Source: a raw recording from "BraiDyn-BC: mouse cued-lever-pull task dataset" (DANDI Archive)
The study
A shared dataset of 25 water-restricted, head-fixed mice imaged over 15 sessions while learning to pull a lever with the right forelimb within 1 s of a tone and hold it for water. Rest and sensory stimulation under anaesthesia were also recorded.

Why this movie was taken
It is one of many recordings collected to relate cortex-wide activity to movement and learning; it was not chosen for its content and may be uneventful. Awake female VGluT1-Cre::Ai162 mouse, training day 6 (22 of 36 trials rewarded). GCaMP6s in excitatory neurons reports population calcium, not single cells. Dorsal cortex through intact skull, olfactory bulbs at top, visual cortex at bottom, left hemisphere on left. Left panel: blue-excited fluorescence. Right: blue minus violet dF/F (brighter = more active), -5.2 to +24.0%, against each pixel's 25th percentile in this clip; some vessel signal remains. 199 frames, 0.3 s apart, each averaging 9 raw frames, so faster events blur; 0-59.4 s. Tone with successful pull 3.8 s, water 4.0 s. Pulling bouts 0.2, 3.8-9.0, 10.4-15.4, 18.7-19.0, 20.3-20.5, 22.8-23.1, 25.5-27.6, 30.5-36.5, 39.5-40.6, 42.5-43.2, 45.1-46.0, 49.0-49.1, 50.3-50.8, 52.2-52.9, 55.4-58.5 s. Main licking 3.9-7.7, 10.4-13.2 s; briefer contacts later. Spatial scale not recorded.

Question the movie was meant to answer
Does activity across dorsal cortex change around the tone, pulls, licking and body movement, and if so where and when?

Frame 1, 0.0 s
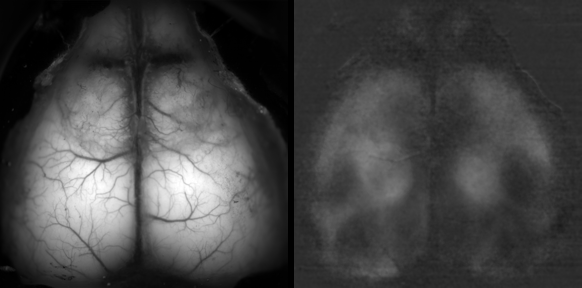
Excitatory neurons across both hemispheres of the dorsal cortex carry GCaMP6s, so the map reports the pooled calcium of cell bodies and neuropil in each area, weighted toward the upper layers. Frontal motor areas help plan and drive movement, somatosensory areas behind and lateral to them receive touch and limb feedback, and retrosplenial and visual cortex lie further back. Long-range callosal and thalamic connections link these areas, so mirror-image regions often rise together. The right forelimb is controlled and sensed mainly by the left hemisphere. The recording asks how these networks respond as a thirsty, partly trained mouse hears a tone, pulls, licks and moves.

The cortex is already moderately and unevenly active before the tone. Calcium is raised in paired patches midway back, probably limb and trunk somatosensory cortex, and along the anterolateral cortex of both hemispheres, while medial frontal and much of posterior cortex stay near baseline. The left central patch is broader and reaches further forward and outward, which would fit right-limb use. A brief lever movement at 0.2 s falls within this frame's averaging window, but GCaMP6s decays slowly, so earlier movement or posture could equally contribute. One frame cannot separate these.

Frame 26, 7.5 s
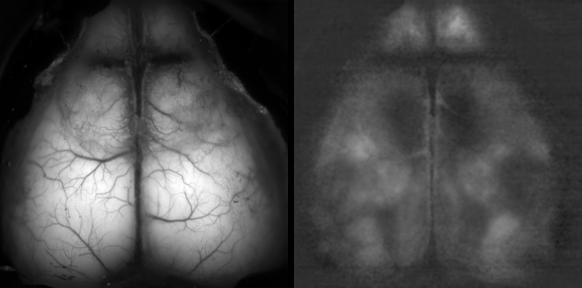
The cortex passes through three states around this trial: quiet, a posterior-midline surge that comes before the tone, then strong sensorimotor activity as the mouse pulls and licks. By 2.4 s the limb-trunk and lateral sensorimotor areas have sunk below baseline while retrosplenial calcium is already climbing. By 3.3 s visual cortex and its lateral neighbours have joined and retrosplenial signal reaches about 12%, with medial frontal cortex rising only slightly and the limb-trunk patches still dark. That frame ends before the tone and pull at 3.8 s, so neither evoked the surge. Arousal, eye movement or an early postural adjustment could have; a minute displacement of the brain in the same frame favours movement. At 3.6 s the surge is already fading.

From 4.2 s limb-trunk and anterolateral cortex are strongly active on both sides, probably from limb, trunk and orofacial feedback, and the load sensor registers more body movement. The limb-trunk response is slightly stronger on the right at 5.1 s but on the left by 6.9 s. It is therefore essentially bilateral, which weakens my right-limb reading. The medial frontal patches stay low, and by 7.5 s the response is subsiding.

Visual cortex rises later, first on the right. The olfactory bulbs recover from a deep dip, perhaps with sniffing; the bright midline vessels are probably residual haemodynamic or motion signal.

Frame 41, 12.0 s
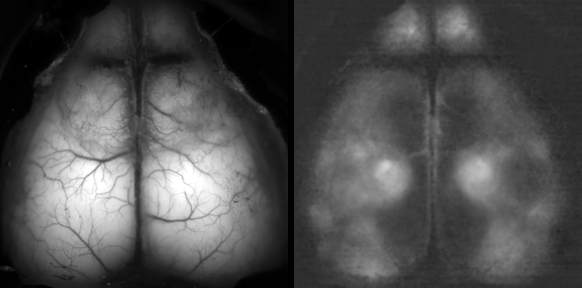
The sensorimotor cortex is not simply relaxing from one response; it rises and falls with the mouse's bouts of action, so the decline I described at 7.5 s was only a lull. Limb-trunk areas strengthen again on both sides from 7.8 s, and right anterolateral cortex by 8.4-9.0 s, after a small retrosplenial rise at 7.5 s has faded. All of these fall close to baseline by 10.2 s, after the lever bout ends at 9.0 s. Pulling and licking resume at 10.4 s, and these areas have recovered by 11.4 s.

By 12.0 s the strongest activity is in compact, nearly symmetrical limb-trunk patches, probably including hindlimb cortex. That symmetry favours bracing or whole-body movement over right-forelimb feedback alone, though callosal input could contribute. Medial frontal cortex stays low.

Visual cortex follows a different course: the right side stays active at 9.6 s and both sides at 10.5 s, while sensorimotor activity fades. A brief left lateral focus at 10.5 s may be barrel cortex responding to whisker contact or whisking.

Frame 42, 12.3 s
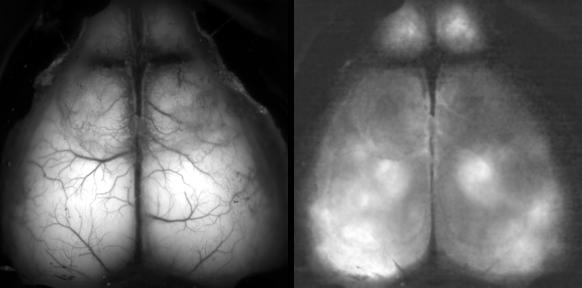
The posterior cortex of both hemispheres abruptly becomes active while the mouse is still pulling and licking, and the rest of dorsal cortex rises with it. Within one 0.3 s step, calcium in left visual cortex climbs from about 7 to 23%, with a smaller rise on the right, and the left response merges forward toward the trunk and posterior parietal region. Retrosplenial cortex gains about 8-11 points and medial frontal cortex about 5, both from near baseline, so the cortex-wide component is substantial. The already active limb-trunk patches gain about 5 points, so excitation is still added mainly behind and lateral to them.

The load sensor's strongest body movement falls in this two-second window, so a vigorous movement or arousal shift is a likely driver. Arousal alone need not act uniformly: in voltage imaging it transiently depolarised primary visual and auditory cortex but hyperpolarised barrel and a secondary visual area (PMC5883328). The lateral areas rise here too, which points to movement or other drive. Eye movement or changing visual input could explain the posterior and left bias. No new tone is listed, and averaging hides where the rise began. So rapid a rise fits GCaMP6s better than slow blood-flow change.

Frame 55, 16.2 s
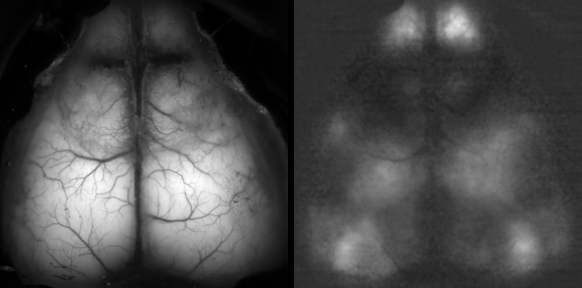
The surge at 12.3 s grew into a cortex-wide activation in which visual, retrosplenial, medial frontal and limb-trunk cortex all peaked at about 12.6-12.9 s and anterolateral cortex near 13.5 s. An arousal or whole-body movement burst could produce this, and the load sensor records the clip's strongest movement at 12-14 s, staying high to 16 s; residual haemodynamic or motion signal probably brightens the midline vessels.

The decline is regionally ordered. Anterior frontal cortex falls from about 13.5 s, just after licking ends at 13.2 s, and is near baseline by 15.0 s. A limb-trunk and lateral somatosensory band instead persists on both sides and drops only at 16.2 s, after the lever bout ends at 15.4 s. Frontal and somatosensory areas therefore probably follow different parts of the behaviour, orofacial action and limb or body feedback, with slow GCaMP6s decay prolonging both.

Visual cortex again departs from this trend: after the left excess fades, compact foci on both sides hold their level at 16.2 s as somatosensory activity weakens. Eye movement or visual input is possible, but neither is measured here. The olfactory bulbs also run separately, reaching their strongest activity so far at 15.9 s, perhaps with sniffing.

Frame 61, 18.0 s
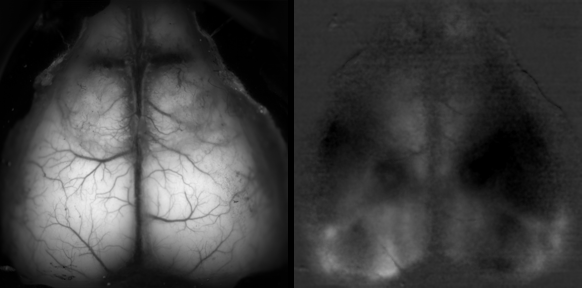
With the lever released and no main licking, the cortex shifts from a movement-related state to a quiet one resembling the pre-tone pattern. Limb-trunk and lateral somatosensory activity falls steadily to near baseline by 16.8 s, then sinks below it by 18.0 s, most deeply and widely on the right; body movement drops sharply over the same period. Loss of limb and body feedback probably withdraws excitation there; local inhibition or residual blood-volume signal could deepen the dip. Medial frontal and anterior retrosplenial cortex instead rise modestly at 16.8 s and stay relatively high, so this is a redistribution rather than global silencing.

Visual cortex reorganises too. The paired foci fade by 17.1 s, the right posterior region dips until 17.4 s, and by 18.0 s activity surrounds the former foci, strongest on the left. This probably engages different retinotopic zones or higher visual areas, perhaps after an eye movement. Olfactory bulb activity also fades. Sharp skull-edge lines at 18.0 s suggest slight motion, but the broad changes began earlier.

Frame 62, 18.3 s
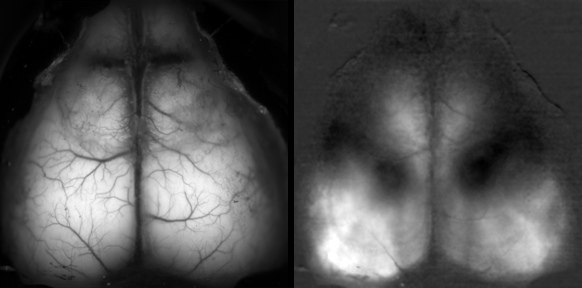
The posterior cortex of both hemispheres surges again, this time while the limb-trunk and anterolateral somatosensory areas stay below baseline, as they did in the surge before the tone. Within one 0.3 s step, calcium rises steeply across visual cortex and its lateral and anterior neighbours. The left hemisphere leads, and its activity reaches toward posterior parietal cortex. The dim foci seen at 18.0 s fill in, so that surrounding activity may have been the start of this event rather than a separate retinotopic pattern.

Paired medial frontal patches, probably secondary motor cortex, strengthen together with retrosplenial cortex, gaining about 6-8 and 5-7 points. In other mouse work, medial frontal, retrosplenial and visual areas are strongly interconnected, so they may be recruited as one network here; before the tone, the frontal part was weaker.

The 12.3 s surge came during pulling and licking; this one, like that at 3.0-3.3 s, comes with neither recorded, so such surges do not require them. Both precede lever movement, here at 18.7 s, by under half a second, so preparation is possible. A minute displacement of the brain accompanies this surge too, so a postural change, arousal or eye movement may already be under way.

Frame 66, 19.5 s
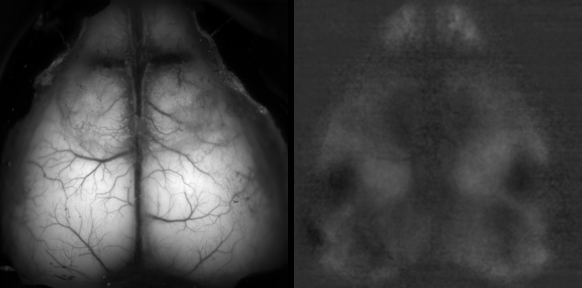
The posterior surge proves brief, and the cortex reverses its pattern as the limb-trunk areas come back on. Visual and neighbouring calcium drops sharply by 18.6 s, when retrosplenial cortex peaks, and nears baseline by 19.5 s, much faster than the decline after 12.9 s, so the underlying excitation was probably a short burst.

Frontal activity first spreads outward from the medial patches at 18.6 s, then fades, leaving medial frontal cortex low. Meanwhile the limb-trunk areas climb out of their dip and form modest paired patches by 18.9 s. Their timing fits the lever movement at 18.7-19.0 s and the lick contacts recorded with it, but recovery is already under way at 18.6 s, so preparation, posture or averaging across the movement could contribute. The bilateral pattern again favours body movement over right-limb feedback alone.

Compact lateral zones, probably barrel cortex, stay low on both sides and deepen by 19.5 s, perhaps through weaker whisker input or local inhibition. The olfactory bulbs brighten separately at 19.5 s, possibly with sniffing.

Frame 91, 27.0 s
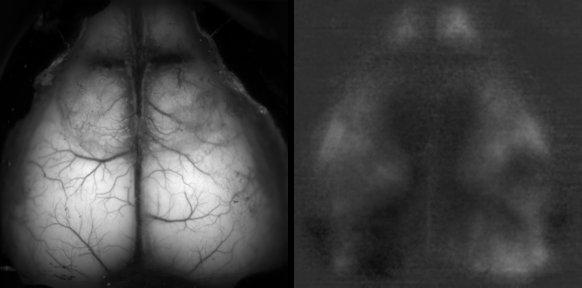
The cortex keeps alternating between a limb-trunk state tied to brief lever use and a posterior-midline state between pulls. Compact paired limb-trunk patches are active at 20.7 and 23.4 s, just after short pulls, the second time with anterolateral somatosensory cortex, consistent with limb and body feedback. At 21.9-22.2 s, before the 22.8 s pull, they dip while medial frontal, retrosplenial and left visual cortex rise. At 24.6 s the dip returns with medial frontal cortex low too, and at 25.2 s retrosplenial and visual cortex surge on both sides while limb-trunk cortex is still at its deepest, about 0.3 s before pulling resumes at 25.5 s. Frontal cortex barely joins that surge. The 20.3 s pull had none before it, so surges do not precede every pull.

Pulling then brings limb-trunk cortex only just above baseline by 25.8 s. By 27.0 s activity concentrates anterolaterally on both sides, with a right visual focus.

Activity rings dimmer visual centres at 21.9-22.2 s (left) and 25.2-25.8 s (both sides). This recurrence weakens my 18.3 s idea that the ring was merely a surge beginning; primary visual cortex may be spared relative to higher areas. The olfactory bulbs dim both times, perhaps reflecting a shared change in state or sniffing.

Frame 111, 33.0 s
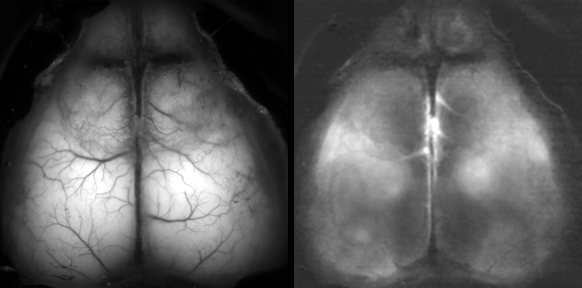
The cortex completes another switch from the quiet posterior state to sensorimotor activity, but in two waves rather than one. After the pull ends at 27.6 s, limb-trunk, anterolateral and left visual cortex briefly reactivate by 28.2 s, then sink by 29.1-29.4 s. Retrosplenial cortex is already rising at 29.4 s; visual cortex surges at 30.0 s, left stronger, and retrosplenial and modest medial frontal activity peak at 30.3 s, while the olfactory bulbs dim. As at 3.3, 18.3 and 25.2 s, this comes within half a second of the next lever movement, so preparation or an arousal shift gains some support, though surges also occur during pulling.

After pulling starts at 30.5 s, the posterior surge fades and anterolateral cortex rises to about 8% by 30.9 s, probably forelimb or orofacial areas. It then collapses to near baseline at 31.5 s, with limb-trunk cortex below it, although the lever bout continues. A second, larger wave builds from 32.1 s and reaches strong anterolateral and paired limb-trunk activity by 33.0 s, when body movement is high and lick contacts have resumed at 32.7 s. Whole-body or orofacial movement therefore explains this wave better than pull onset alone. Bright midline vessels and skull edges suggest blood-flow or motion signal inflates the diffuse component.

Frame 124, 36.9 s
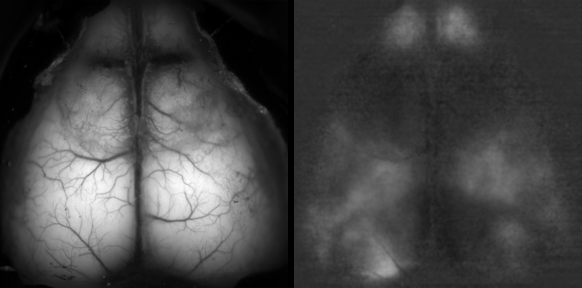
The cortex passes from broad frontal-sensorimotor activation to a sustained somatosensory pattern during one long pull, then begins to switch off near release. Anterolateral and limb-trunk activity peaks at 33.3-33.6 s, but frontal cortex fades by 34.8 s while paired limb-trunk and lateral somatosensory areas stay active through 36.3 s. The frontal fall follows the end of lick contacts at 33.6 s, repeating the frontal-first decline after licking stopped at 13.2 s, so frontal activity may track orofacial action. Body movement meanwhile reaches its second-highest level at 34-36 s, so limb and body feedback probably sustains the somatosensory areas. Limb-trunk activity also shifts from slightly stronger on the right at 33.3 s to stronger on the left from 35.1 s, as expected if right-limb feedback weighs more while the lever is held. These areas weaken sharply by 36.9 s, just after the lever bout ends at 36.5 s. The bright midline vessels fade along with the frontal signal, so haemodynamics or motion probably inflated it.

Both olfactory bulbs switch on by 33.6 s, peak around 34.2 s and remain active as frontal cortex falls, perhaps through sniffing-driven mitral and tufted cells. Retrosplenial cortex stays low, while a compact left posterior visual focus outlasts much of the somatosensory decline, again showing separate timing.

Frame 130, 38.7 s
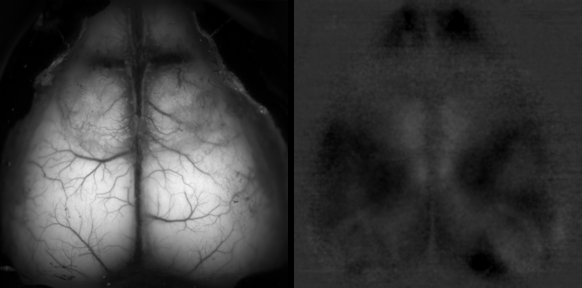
With the lever released, the cortex enters the quiet state one area at a time, and left visual cortex is the last to switch off. Limb-trunk activity fades by 37.2 s and sinks below baseline on both sides by 37.5-37.8 s, probably as limb and body feedback ends. The olfactory bulbs shut down faster, losing most signal by 37.2 s, perhaps as sniffing changes.

Meanwhile the left posterior focus spreads through visual and lateral cortex, peaks near 37.5 s and is gone by 38.4 s. The right side responds only weakly and laterally, while its medial visual region dips. Such asymmetry fits eye movement or one-sided visual input better than arousal alone. Retrosplenial cortex stays near baseline, and the event follows a pull and ends over 1 s before the next, so it differs from the bilateral posterior-midline surges seen before pulls.

At 38.4 s lateral and visual cortex dip deeply on both sides, then partly recover by 38.7 s, leaving a right visual focus low. Medial frontal and anterior retrosplenial cortex stay modestly raised, repeating the 18.0 s redistribution.

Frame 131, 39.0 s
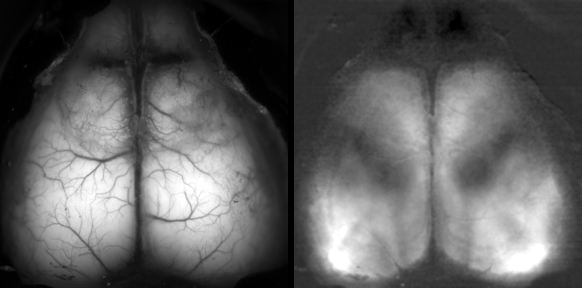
The dorsal cortex leaves its quiet state in a single 0.3 s step, with a posterior-frontal surge that is weakest in the limb-trunk areas. Excitatory calcium rises most in posterior and lateral visual cortex of both hemispheres, by about 20 points, and by about 13 in retrosplenial and medial frontal cortex. An oblique band from limb-trunk toward anterolateral somatosensory cortex lags on both sides, probably because limb and body feedback is still weak. The olfactory bulbs stay low, so they are not recruited.

Unlike the one-sided event at 37.5 s, this surge is nearly symmetrical, which favours a shared arousal or network drive, although visual input remains possible. The right visual region that was low at 38.7 s joins in, and the strongest response lies just lateral to it, while a dimmer patch persists within right visual cortex.

As at 3.3, 18.3, 25.2 and 30.0 s, the surge comes within about half a second of lever movement (39.5 s), and here also before lick contacts that begin at 39.3 s, adding support for preparation or an early movement. A minute displacement of the brain accompanies it. The midline vessels stay dim, arguing against blood flow as the main source, though a slight background lift suggests a small non-neural contribution.

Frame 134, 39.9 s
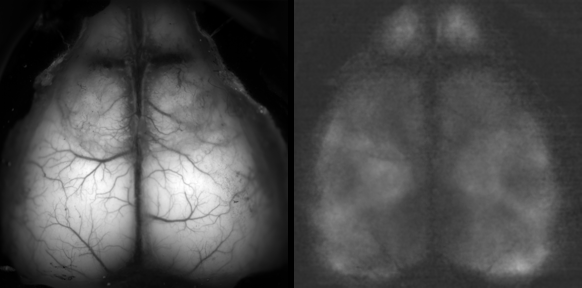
The cortex swaps its posterior-frontal surge for a weak limb-trunk pattern as the mouse starts to lick and pull, repeating the 18.3-19.5 s sequence. Visual cortex has already lost about a third of its calcium by 39.3 s, before or around lever movement at 39.5 s, and falls steadily after that, so the excitation was a brief burst. The limb-trunk dip fills in at the same time. Lick contacts begin at 39.3 s, so orofacial and probably postural movement starts before the lever registers; bright vessel edges at 39.3 s fit slight motion.

Activity is nearly even across areas at 39.6 s, then recedes from medial frontal and retrosplenial cortex, leaving modest limb-trunk patches by 39.9 s. The left patch is only slightly stronger, too little to show right-limb feedback. Probable barrel zones stay dimmer on both sides, as at 19.5 s, and a small right posterior visual focus outlasts the surge.

The olfactory bulbs rise steadily as cortex falls, perhaps with sniffing, so their drive is separate.

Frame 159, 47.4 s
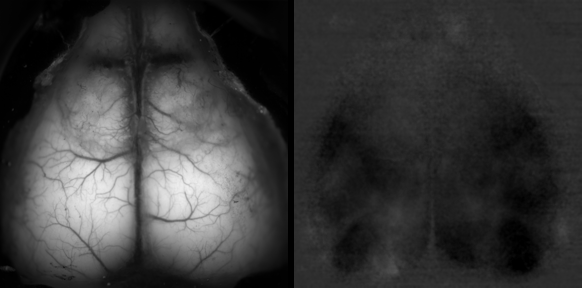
The cortex runs two more cycles between the posterior-midline and limb-trunk states, in step with short pulls, then settles into quiet. At 42.0 s, half a second before the 42.5 s pull, visual cortex and retrosplenial cortex surge on both sides, with medial frontal cortex barely involved, and by 42.3 s an oblique somatosensory band stands out below baseline. By 43.5-43.8 s, after release, only compact limb-trunk patches, probably hindlimb cortex, stand out from depressed surroundings, as they did less starkly at 41.1 s; lingering posture feedback or slow GCaMP6s decay could sustain them.

The next cycle opens differently. At 44.4 s frontal patches and paired lateral foci, probably barrel cortex, switch on; by 44.7 s retrosplenial cortex is as active as at 42.0 s but visual cortex much less so. The midline can thus be recruited with different partners before a pull. Vessels are bright at 45.0-45.3 s as licking and pulling begin, and by 45.6-46.2 s limb-trunk and anterolateral activity is broad and bilateral.

The olfactory bulbs are low at 42.3 and 45.0 s and high after each pull, so my claim of separate drive now looks too strong; shared state or movement-linked sniffing may couple them.

At 47.4 s lateral and visual cortex sink below baseline while medial frontal cortex stays near it, resembling 24.6 s: quiet without a surge.

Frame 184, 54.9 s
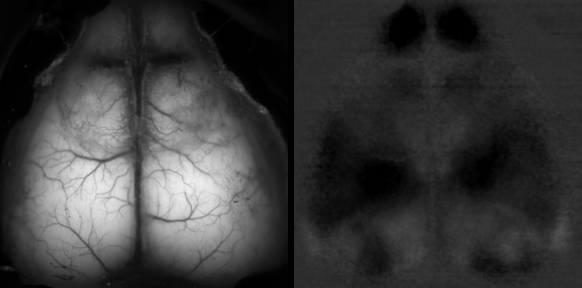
The cortex runs through three more short pulls and returns to its quiet state, but visual activation now takes different forms. At 48.0-48.9 s, before the 49.0 s pull, left visual and retrosplenial cortex are active while right visual cortex stays near or below baseline, favouring eye movement or one-sided input over a uniform arousal drive. At 49.8 and 53.7 s both visual regions are active while retrosplenial cortex stays low. Each of these grows into a brief posterior surge with moderate retrosplenial activity: at 50.1 s, strongly left and just at the 50.3 s pull, and at 54.0 s, on both sides with no pull for over 1 s. A surge therefore does not guarantee a pull.

By 51.0 s compact limb-trunk patches stand between depressed medial frontal and probable barrel areas. At 51.6 s the left hemisphere falls more deeply and widely than the right. Far lateral foci appear on both sides at 51.9-52.5 s, stronger on the right, possibly auditory or temporal cortex, although no tone is listed. The 52.2 s pull brings diffuse frontal-sensorimotor activity without a prior surge; bright vessels suggest blood flow or motion inflates it.

At 54.9 s limb-trunk cortex dips deeply, while midline cortex and a ring around dimmer visual centres stay relatively high, as at 21.9 s. Both olfactory bulbs sink too. They were not raised at 53.7 s, so they do not reliably rise after every pull.

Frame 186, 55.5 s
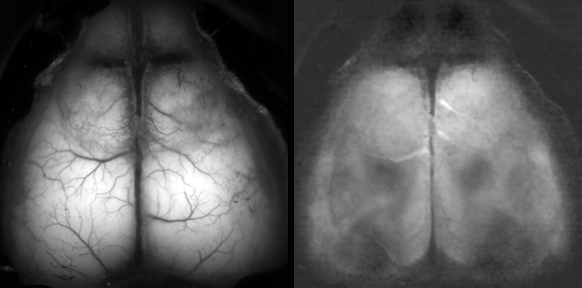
The cortex leaves quiet by a different route this time: frontal motor areas lead, and the visual centres are largely spared. By 55.2 s excitatory calcium rises steeply across both frontal lobes, probably secondary and primary motor cortex, with weaker activation along retrosplenial, posterior parietal and far lateral cortex. This averaged frame may include lever onset at 55.4 s, but so large a GCaMP6s rise probably began earlier, fitting motor preparation, early body movement or arousal. The earlier posterior surges before pulls are therefore not a fixed preparatory pattern.

By 55.5 s activity has spread into lateral sensorimotor cortex, and the limb-trunk dips partly fill, probably as limb and body feedback arrives. Those areas and primary visual cortex still lag on both sides, so the drive is broad but not uniform. The olfactory bulbs also recover from their deep dip without joining strongly.

Bright vessels at 55.5 s suggest motion or blood flow adds signal, but they were faint at 55.2 s, when frontal cortex was already strongly active.

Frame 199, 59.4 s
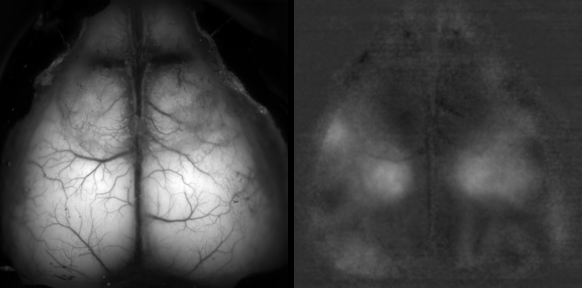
The cortex passes its excitation from frontal motor areas to somatosensory areas during the last long pull, then starts to switch off after release. By 56.1 s medial frontal and retrosplenial activity recedes while bilateral anterolateral foci, probably forelimb or orofacial cortex, strengthen, as brief lick contacts occur (55.8-56.3 s); they stay strong at 56.7 s after the bright vessels have faded, so blood flow or motion alone cannot explain them. Limb-trunk areas fill in moderately by 56.4-56.7 s, dip slightly, then rise again to compact, strong patches at 58.2-58.8 s, larger on the left. This second rise repeats the late wave at 33.0 s and fits bracing or limb and posture feedback better than pull onset; the left excess would fit right-limb feedback.

The olfactory bulbs switch on by 56.7 s, stay at their peak from 57.0 to 57.6 s as frontal cortex quiets, and are nearly silent by 59.4 s, perhaps tracking sniffing. Left visual cortex stays more active than right from 57.6 s, again separately timed.

After release at 58.5 s, limb-trunk patches weaken but persist at 59.4 s with a small left anterolateral focus, through residual feedback or slow GCaMP6s decay; frontal cortex is low, and the clip ends before full quiet.

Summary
Excitatory neurons across the dorsal cortex work as linked areas that trade activity as the mouse moves and rests. During longer pulls, calcium rises in anterolateral sensorimotor cortex and paired limb-trunk somatosensory patches (5.1, 33.0-36.3, 58.2-58.8 s), probably from limb and body feedback. Frontal activity fades first, twice just after licking stopped (13.2, 33.6 s); the patches weaken around or after release (16.2-18.0, 36.9-37.8 s). At rest, limb-trunk and lateral areas sink below baseline while midline cortex often stays higher (18.0, 38.4-38.7, 54.9 s). Posterior and retrosplenial cortex interrupt this with brief surges, joined by medial frontal cortex to a varying degree (3.3, 18.3, 22.2, 25.2, 30.0, 39.0, 42.0 s). One surge during pulling and licking grew into cortex-wide activation (12.3-12.9 s), at the clip's strongest body movement. A frontal-led activation came around the last long pull (55.2 s). Visual cortex and the olfactory bulbs partly follow their own time courses. Midline vessel signal, as at 33.0 s, probably reflects blood flow or motion.

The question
Yes for pulls and body movement, partly for the rest. From just before to just after the fourteen pull onsets from 3.8 s, limb-trunk and anterolateral signal typically rises by about 5 points while retrosplenial and visual signal falls by about 3. Limb-trunk activity averages 7.7% (left) and 7.4% (right) during pulling, against 1.2-1.6% otherwise, so right-forelimb control alone does not explain it. It also follows the load sensor closely in 2 s averages (rank correlation about 0.76), as does anterolateral cortex, whereas posterior retrosplenial cortex shows none; bracing or whole-body movement is likely. The tone is unresolved: it came once, the preceding surge peaked before it, and pulling followed at once. Eleven unanswered tones in a later session of this mouse gave no consistent change in these areas. Licking overlaps pulling, but pulls without licking recruit similar areas, so it is not required there.

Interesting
1. Retrosplenial cortex, usually with visual cortex, rose within about 0.9 s before nine of fourteen pulls (3.8, 18.7, 22.8, 25.5, 30.5, 39.5, 42.5, 45.1, 49.0 s), more than shifting the pull times would give. A minute brain displacement accompanies many surges, so posture or arousal may already be changing. Confidence is moderate for the timing, low for preparation: surges also came at 12.3 and 54.0 s and repeatedly without pulls in a later session of this mouse, and two other mice showed no such rise before their pulls. In other mice pulling by choice, limb cortex predicted pulls best and visual cortex least (PMC9671502). Pupil and body video over many pulls and matched rest would test this; silencing retrosplenial cortex would test its role.

2. The olfactory bulbs switch on in bouts, strongly at 15.9 s and again near 34.2, 40.2 and 57.3 s, often as frontal activity falls. Sniffing could drive this. The bouts are clear; the cause is a guess. Record respiration and block the nostrils.

3. Visual activity can be one-sided (37.5, 48.6 s) or ring dimmer centres (21.9, 25.8, 54.9 s), suggesting eye movement or sparing of primary visual cortex. Confidence is moderate for the patterns, low for the explanation. Combine eye tracking, retinotopic mapping and recording in darkness.

